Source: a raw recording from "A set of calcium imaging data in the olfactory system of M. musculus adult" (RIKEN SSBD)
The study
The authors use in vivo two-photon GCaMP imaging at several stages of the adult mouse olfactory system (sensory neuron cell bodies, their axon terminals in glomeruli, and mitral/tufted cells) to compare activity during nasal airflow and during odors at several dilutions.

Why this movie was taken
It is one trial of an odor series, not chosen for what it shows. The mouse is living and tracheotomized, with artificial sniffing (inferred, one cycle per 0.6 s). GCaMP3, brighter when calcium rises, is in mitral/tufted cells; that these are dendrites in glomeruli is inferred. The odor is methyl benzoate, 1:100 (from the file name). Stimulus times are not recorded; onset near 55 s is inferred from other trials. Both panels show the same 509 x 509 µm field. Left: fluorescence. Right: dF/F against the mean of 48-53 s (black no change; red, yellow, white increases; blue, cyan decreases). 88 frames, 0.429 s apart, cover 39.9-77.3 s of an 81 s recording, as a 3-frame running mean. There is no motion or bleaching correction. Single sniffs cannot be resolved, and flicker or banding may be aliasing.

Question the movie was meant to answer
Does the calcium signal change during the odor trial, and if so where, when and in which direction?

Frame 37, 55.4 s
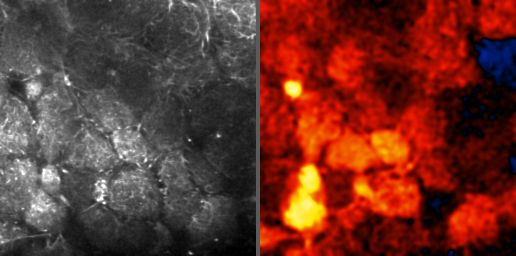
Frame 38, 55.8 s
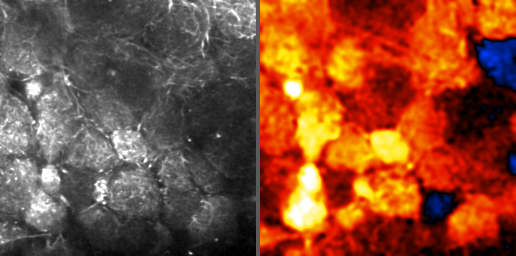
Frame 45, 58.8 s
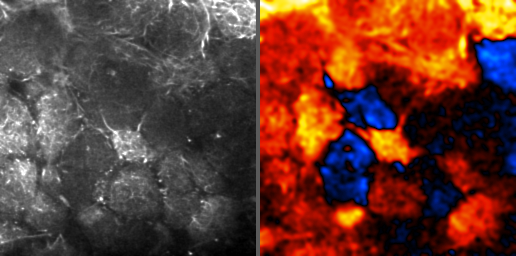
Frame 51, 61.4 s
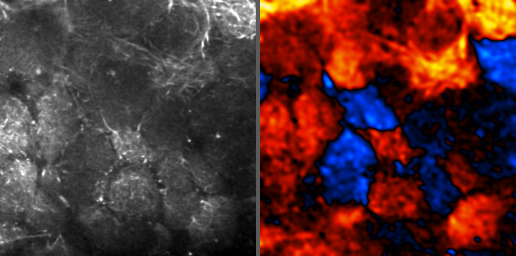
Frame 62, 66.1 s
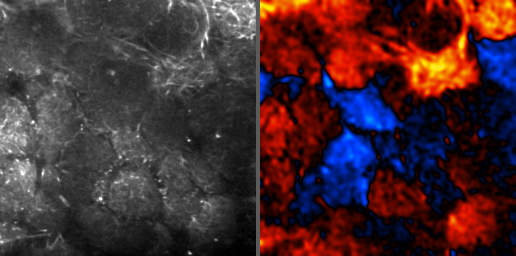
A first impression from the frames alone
Suppression comes in two kinds: fast and odor-locked with quick release, or delayed and outlasting the odor. The fibre-rich edge territory and the small patch beyond the puncta-bordered glomerulus fall below baseline by 55.4-55.8 s with no clear excitation first. Both turn around with the shared change near 67.4-67.8 s: the edge territory returns to baseline and later exceeds it, and the area overlapping the small patch is clearly raised by 68.7 s. The two central territories are excited first and fall only at 56.7-58.0 s. They ignore the inferred offset; the larger recovers about 6-8 s later and the other does not recover by the end. These onset and release times suggest two mechanisms (inference). Fast lateral inhibition or loss of airflow-driven input could explain the first. A slow process started by the glomerulus's own excitation, such as GABA-B presynaptic inhibition or receptor adaptation, could explain the second.

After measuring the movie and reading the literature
Two timings of odor suppression in olfactory glomeruli
When a strong odor arrives, 2 unexcited patches of the mouse olfactory bulb dim at once and rebound when it stops, while 3 others flare briefly, then dim and stay dim for about 6 seconds or more after the odor.

What could not be tested comes first. There is no axon-terminal imaging, drug, blank, other odor or dilution, and only one field in three trials. The timing is therefore shown; the two mechanisms are not.

Mitral and tufted cells are active without odor, partly because airflow excites sensory neurons, so a glomerulus can dim when odor arrives. The first reader saw two ways of dimming, and the pixels agree. The right-edge territory shows no rise, is below baseline by 55.4 s in 3 of 3 trials, loses a third of its signal, and crosses baseline at about 67.8 s with overshoot. The small patch does this weakly. The large central territory first rises 56-72%, turns negative at 57.5-58.4 s and recovers at about 75 s; the one above it is still 27-40% down at the end.

Among 45 segmented regions, 2 were suppressed without excitation, 3 were excited and then suppressed during odor, and 16 were excited and suppressed after it. The signal steps up at offset in 2 of 2 unexcited regions and down in 19 of 19 excited ones. The delayed kind also steps slightly down, so it does not ignore the offset, and its onset grades into the later undershoots. It is best read as the early end of a depression that follows excitation.

The slow scan turns a 0.6 s sniff into a 0.66 Hz ripple. In the first 5 s after odor this ripple is back to 1.04-1.08 of its earlier size in the 2 unexcited regions and is 0.11-0.14 in the 3 delayed ones; by 72.5-77 s these reach 0.22, 0.54 and 1.37. The fit recovers an added ripple, and no shifted frequency was found.

Against this reading: ripple and brightness move together, so the ripple is not independent evidence; recovery is graded; and baseline ripple does not predict suppression during odor.

Could processing have made it? The 3-frame mean shrinks the ripple to about a fifth (calculated), equally in every window, and blurs onset by about a frame. It could hide a very brief excitation but cannot create opposite offset steps. The excerpt ends at 77.3 s, so full recovery is unseen.

Sensory adaptation or block is my preferred cause of the lasting depression, with peripheral habituation as support. The nearest paper, PMC13066794, already reports inverted post-odor responses and argues against simple adaptation. What is left as new is the ripple comparison. The likely source, Iwata et al. 2017, was not read.

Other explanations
1. One continuum (0.25). For: negative onset among excited regions runs from 57 through 61-64 to 67-68 s; ripple recovery is graded (0.22, 0.54, 1.37). Against: offset step is up in 2 of 2 unexcited and down in 19 of 19 excited regions. Two regions cannot show bimodality.

2. Slow GABA-B presynaptic or other bulb inhibition for the delayed kind (0.3). For: it follows the glomerulus's own excitation. Against: it must last over 10 s in one region; PMC4585128 found nerve-stimulated responses not significantly reduced after prolonged odor, on another timescale. Not excluded.

3. Cause of the fast kind: lateral inhibition or reduced sensory drive (receptor suppression). Undecided. PMC8059884 finds MT suppression nearly always with glutamate suppression, favouring reduced input, but suppressive calcium responses outnumbered glutamate ones in anesthetized mice.

4. Masked brief excitation in fast regions (0.1). A 3-frame mean at 0.43 s could hide it; edge half-fall is already at 55.3-55.6 s.

5. Out-of-focus light causing the early central peak. Possible for the territory above the centre (+0.20 to +0.39), unlikely for the large one (+0.56 to +0.72). Untested.

6. Motion, focus, bleaching (below 0.03): drift 0.4 px or less, opposite signs side by side, repeats in 3 of 3 trials.

7. Airflow change at valve switching: could add to the fast fall, but ripple holds or rises in several excited regions during odor (up to 3.9-fold among rhythmic ones), so flow did not stop. No blank trial tests it.

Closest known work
Nearest, PMC13066794 (passages read): mouse mitral/tufted glomerular dendrites, 5 s odor; ON and OFF patterns are anticorrelated and OFF persists. Same: suppressed-then-rebounding and excited-then-depressed glomeruli. Left as new: loss and return of the sniff-rate ripple compared between the two kinds, and early depression during the odor; neither was in the passages read. Its authors favour release from inhibition and say simple sensory adaptation is not enough, which is against my preferred cause of (b).

PMC8059884 (read): purely suppressive (7.2%) and biphasic (3.5%) glutamate responses; MT suppression mostly follows glutamate. Differs: 3-4 s odor, no recovery classes in the passages read.

PMC11908152 (read): suppressed and non-monotonic MTC glomeruli against concentration, modelled by intra- and interglomerular inhibition. Differs: amplitude, not onset and release.

PMC4585128 (read): habituation after 30 s odor reflects reduced peripheral input. Differs: tests later responses.

PMC13116878 (read): glomerulus-specific basal activity, partly airflow-driven. Differs: basal state.

PMC6597857 (read): detecting inhalation-linked suppression depends on baseline activity. Differs: single inhalations.

PMC3610170, PMC4219419 (passages read): odor dynamics; no two-class suppression in the passages read.

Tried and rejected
- Drift, duplicates, saturation: none explains the signal. Nominal detector offset leaves onset times unchanged.
- Two tight clusters: not found; excited regions spread in onset and ripple recovery.
- Baseline ripple predicts suppression during odor: rejected over 45 regions (Spearman -0.13, p 0.40); relates weakly after odor (-0.32, p 0.03) and to the deeper of the two (-0.50, p 0.0005), regions not independent.
- Rhythm lost in every excited region during odor: rejected; many keep or raise it.
- Lasting rhythm loss as a rule: rejected; the large territory is back (1.37) and bottom right about back (1.00) by 72.5-77 s.
- Shift of sniff frequency instead of loss: frequency scan 0.50-0.85 Hz after odor peaks at 0.66 Hz at the edge and stays at or below 0.57% in the territory above the centre.
- No open source paper found.

